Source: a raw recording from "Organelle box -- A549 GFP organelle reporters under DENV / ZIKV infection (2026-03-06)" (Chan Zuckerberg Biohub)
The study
Live A549 human lung adenocarcinoma cells, each well carrying one GFP-tagged organelle marker, were imaged in 3D on a spinning-disk confocal every 6 h in two uninfected wells, one Dengue-virus well and one Zika-virus well per marker.

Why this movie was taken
It is one field of uninfected control well A4, part of a collection allowing organelle and cell appearance to be compared with and without infection. It was not chosen for any event. Left panel: GFP-tagged ATG101, a marker for autophagosome formation sites, as the archive's maximum projection, which may not span the cells' whole depth; reduced in size, fixed contrast, gamma 0.7, brightest parts can saturate. Right panel: label-free phase of the same field, one plane, reconstructed from brightfield. There is no nuclear or membrane stain. Only 4 frames, at 0, 6, 12 and 18 h after the first frame; 0.353 µm per pixel. Cells can move, divide or detach unseen between frames. Bleaching, drift and focus were not corrected. Fields of one well may overlap and are not independent replicates.

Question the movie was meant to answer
How do uninfected cells and their GFP-ATG101 signal look at each time point, and what, if anything, differs between frames?

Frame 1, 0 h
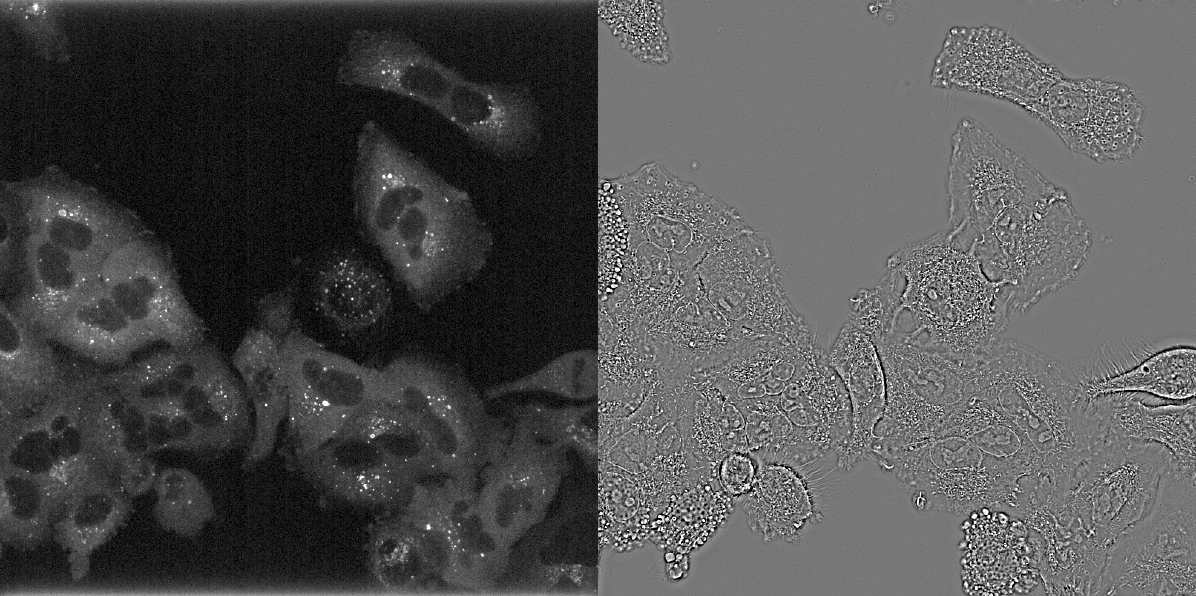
These A549 lung carcinoma cells carry GFP on ATG101, which works with ATG13, FIP200 and the kinase ULK1 to start autophagosomes. From other work, mTORC1 restrains ULK1 in fed cells; when autophagy is induced the complex gathers at sites on the ER, and its partner ATG13 stays there only about 3 min (PMC7138195). Six-hour sampling therefore compares overall state and cannot follow single initiation events. With no virus here, the field gives a baseline for the Dengue and Zika wells.

Now most cells hold ATG101 diffusely in the cytoplasm and largely exclude it from their nuclei, often two or more lobed profiles per cell. Bright puncta cluster beside the nuclei. Some may be initiation sites, but the largest could be tagged protein in lysosomes, aggregates or autofluorescent granules; one marker cannot separate these.

One thick cell at the right border is probably in metaphase: it has retracted, leaving fine fibres on the substrate, and ATG101 is excluded from a bar about 12 by 4 µm instead of a nucleus, as aligned chromosomes would do. It has only faint, sparse puncta, which fits the known repression of autophagy initiation in mitosis (PMC7138195).

A granular cell between the central group and the cell above it keeps many puncta but little diffuse signal. Phase shows it attached and reaching its neighbours, with nucleoli visible, so low expression is likelier than leaked cytosol. A few cells are packed with vesicles or blebs in phase and may be stressed, though most of them still hold ATG101.

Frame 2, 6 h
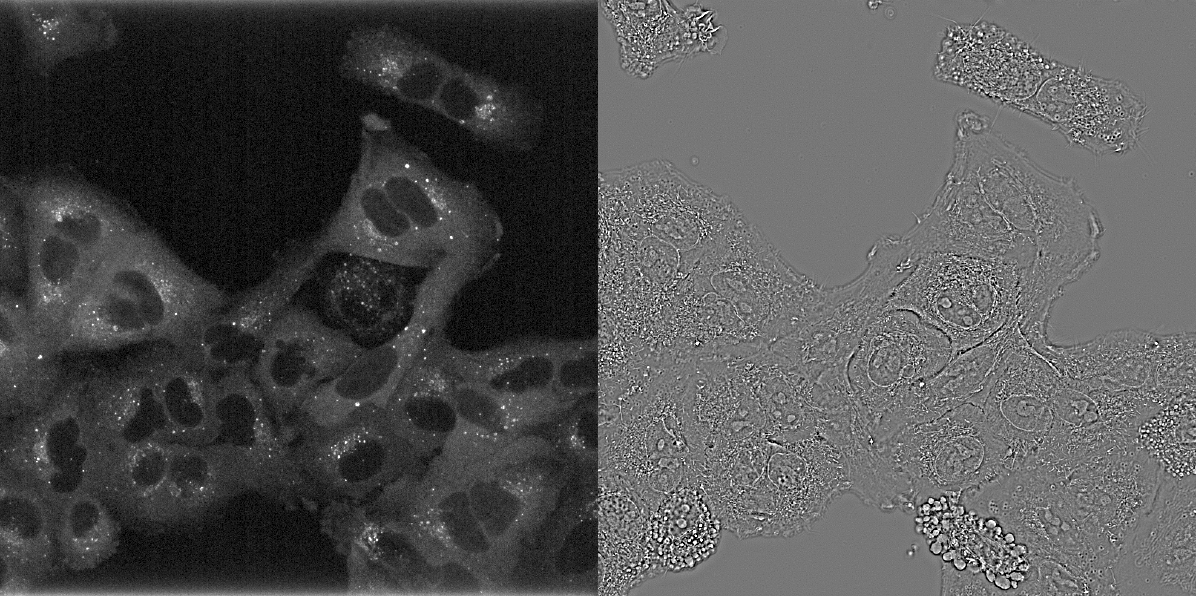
Over these six hours the A549 cells migrated and spread into a more continuous sheet, and cell cover of the field rose from about 62% to 69%. The cell above the central group, linked to it at 0 h only through the dim granular cell, is now joined by ATG101-bright cytoplasm that runs down both sides of that cell.

The metaphase-like cell at the right border is gone, and two nuclei lie side by side there in flat cytoplasm. That is what a completed division would leave, but the daughters were not followed. At the lower edge of the left cells, the small rounded and retracted cells have given way to well-spread cytoplasm with two nuclei, so these cells probably respread. The extra nuclei in the centre could come from immigration or division.

The dim cell keeps a clear nucleus with nucleoli, and its thin margins are barely above empty substrate while its neighbours are several times brighter. It probably expresses little or no GFP-ATG101. Its persistent puncta could then be autofluorescent lysosomes or similar granules, so comparable spots in other cells need caution.

Elsewhere ATG101 stays mostly cytosolic with puncta beside nuclei. The most intense spots are slightly fewer, but puncta per cell area and cytosolic brightness are essentially unchanged, so neither bleaching nor a fall in autophagy initiation is indicated. Several vesicle-packed cells persist without virus; one at the lower left still has nucleoli and diffuse ATG101, so it is not clearly dying.

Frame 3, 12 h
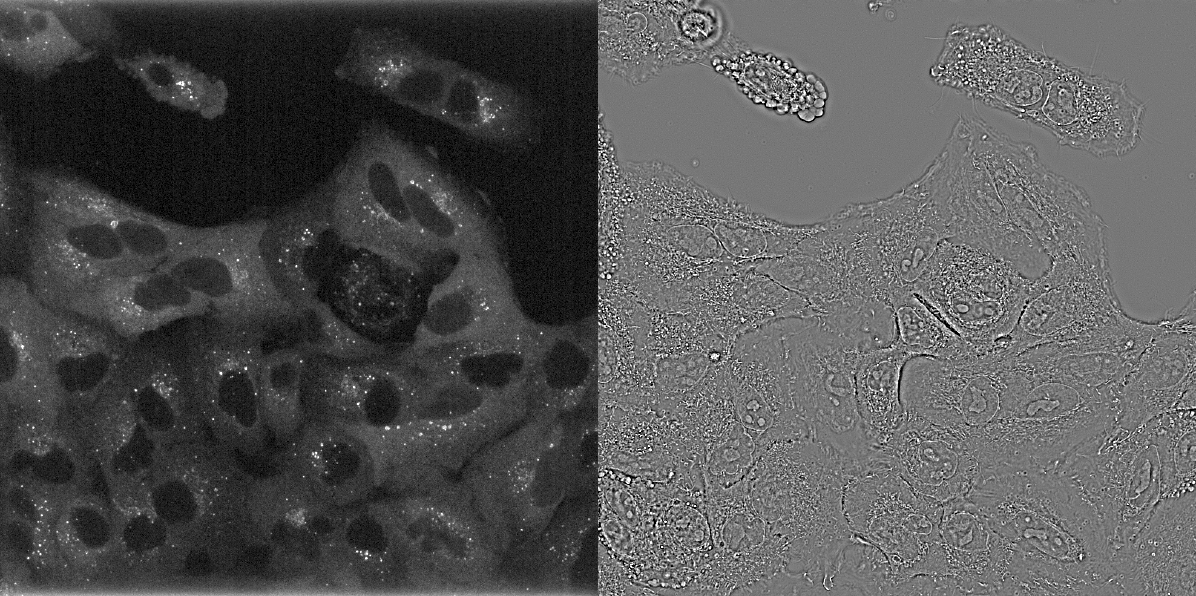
The A549 sheet keeps closing, from about 69% to 80% of the field: cells now cover the open substrate that lay below the central group at 6 h, and the notch between the left island and the central group has partly filled, leaving a smooth concave edge. Migration and spreading probably drive this; division could add cells, but no metaphase plate is visible now.

The strongly blebbed cell at the lower gap is no longer recognizable. It may have detached, moved away or flattened. Flattening is plausible, because the vesicle-packed cell at the lower left appears to have spread: fewer vesicles remain over its nucleus and many line its border. A different-looking blebbed cell now lies beside the upper-left cells. It retains diffuse GFP-ATG101 outside its nucleus, so its membrane is probably still intact despite its stressed appearance. Beside it is a small, round, refractile body with no matching bright ATG101 signal, probably a dying or detached cell or one lying above the projected depth.

The dim cell remains wedged among brighter neighbours and keeps its granular spots, which supports low expression. Elsewhere ATG101 stays mainly cytosolic, with puncta near nuclei and, in one central cell, a bright row beside a nucleus. Puncta per cell area are only about 10% above the earlier frames, and single puncta cannot be matched across six hours, so there is no clear shift in autophagy initiation.

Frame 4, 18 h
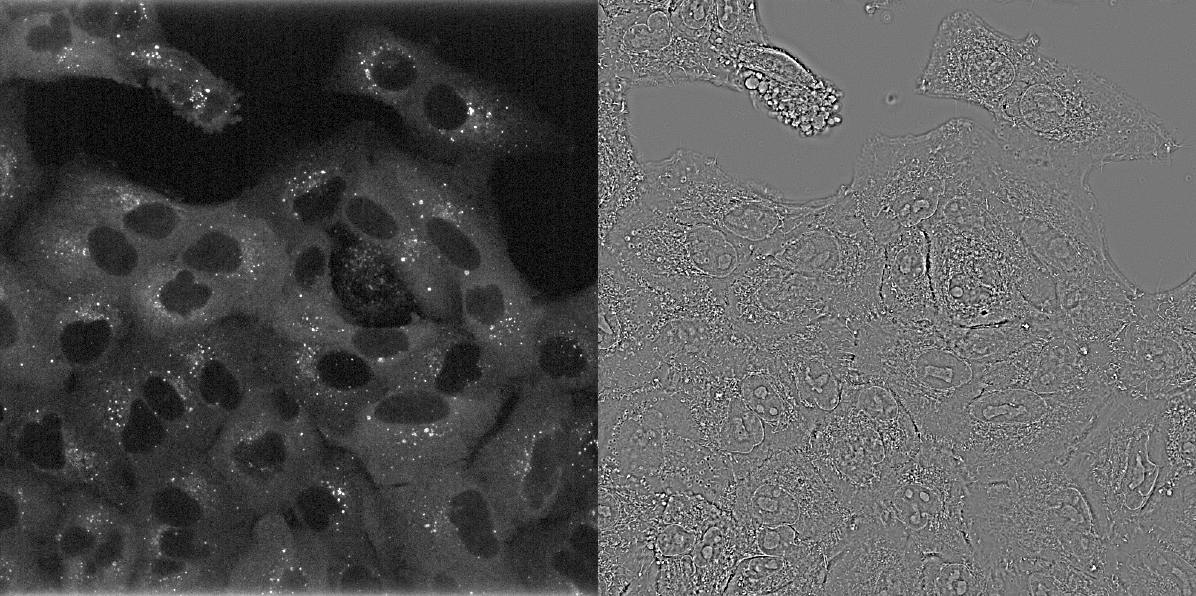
The A549 sheet keeps advancing into open substrate and now covers about 86% of the field: its free edge moves outward on both sides of the central group. The two-nucleus cell beyond it, compact and crowded with vesicles until now, has flattened. It spreads a thin tail, looks less granular in phase and appears to touch the group, while its nuclei move from about 15 to 22 µm apart. Because the edge and this cell shift differently, migration and spreading fit better than stage drift. No mitotic figure is visible.

In the left island, what are probably the same four nuclei have rotated and separated within nearly continuous cytoplasm. One is deeply lobed, but the lower pair was already lobed at 0 h, so lobing is not new. Without a membrane marker, binucleate cells cannot be told from tightly joined neighbours.

The blebbed cell persists, still keeping diffuse ATG101. A smooth ridge with its own cluster of puncta now lies along one side and joins the upper-left cells; it may be a second cell or a respread part of the same one. The cell therefore looks stressed rather than rapidly dying, though its fate is open. The dim cell's dark outline is narrower, either squeezed or partly overlain by brighter neighbours, and remains granular.

ATG101 stays mainly cytosolic with juxtanuclear puncta. Over 18 h these uninfected cells reorganize visibly, while puncta per cell area rise only about 10%, which does not establish a change in autophagy initiation.

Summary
In these A549 cells GFP marks ATG101, part of the ULK1 complex that starts autophagosomes. In other work, the complex gathers at initiation sites for minutes and is otherwise largely cytosolic. At every time here ATG101 is mostly cytosolic, largely excluded from nuclei, with puncta concentrated beside them.

At 0 h the cells form islands, including some rounded or retracted cells, one of them probably in metaphase at the right border. By 6 h that cell is gone and two nuclei lie in its place, and the central group is joined to the cell above it by cytoplasm running around a dim, granular cell. By 12 h cells cover the lower gap. By 18 h the free edge has advanced further, and the two-nucleus cell beyond it has flattened, spread a tail and appears to touch the group. Migration and spreading probably drive closure; division contributes at least potentially. Some vesicle-packed cells persist, and one at the lower left appears to flatten between 6 and 12 h, so this look need not mean death. A blebbed cell seen at 12 h still holds cytosolic ATG101 at 18 h.

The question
The movie answers this partly. All four frames show the same ATG101 pattern: diffuse cytoplasm, dark nuclei and juxtanuclear puncta, with strong differences between cells. What changes clearly is the population: cells cover about 62, 69, 80 and 86% of the field in turn. Cytosolic brightness is steady, so bleaching is not evident. Detected puncta number about 146, 152, 164 and 161 per 10,000 µm² of cell area. The brightest spots dip slightly at 6 h and are most frequent at 18 h, but these shifts are small beside the spread among three other uninfected fields (about 99 to 174), and focus or projection depth could contribute. Puncta cannot be matched over six hours or identified without a second marker, so initiation rate is not measured. One field without infected comparison also cannot show what is specific to uninfected cells.

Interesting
1. At 0 h a thick, retracted cell with radiating fibres excludes ATG101 from a bar about 12 by 4 µm rather than from a nucleus, and has few puncta. This is probably a metaphase plate, and sparse puncta fit the repression of autophagy initiation in mitosis reported elsewhere (PMC7138195). Confidence is good for mitosis, low for repression from one cell cut by the field border. A DNA label and imaging every minute would test it.

2. The dim cell keeps granular spots at all four times with little cytosolic signal, although phase shows it attached with nucleoli throughout. Low expression with autofluorescent lysosomes is likely, which would make some puncta elsewhere suspect. Confidence is moderate. Untagged parental cells, spectral imaging, and FIP200 or WIPI2 with LAMP1 staining would separate these.

3. In the two-nucleus cell beyond the edge, puncta cluster mainly on the outer sides of the nuclear pair at all four times, even as the nuclei move apart by 18 h. It may be a binucleate cell with two organelle centres, or two attached sisters. The arrangement is fairly clear, its cause uncertain. Membrane, DNA, centrosome and lysosome labels, with imaging every few minutes, would distinguish these.

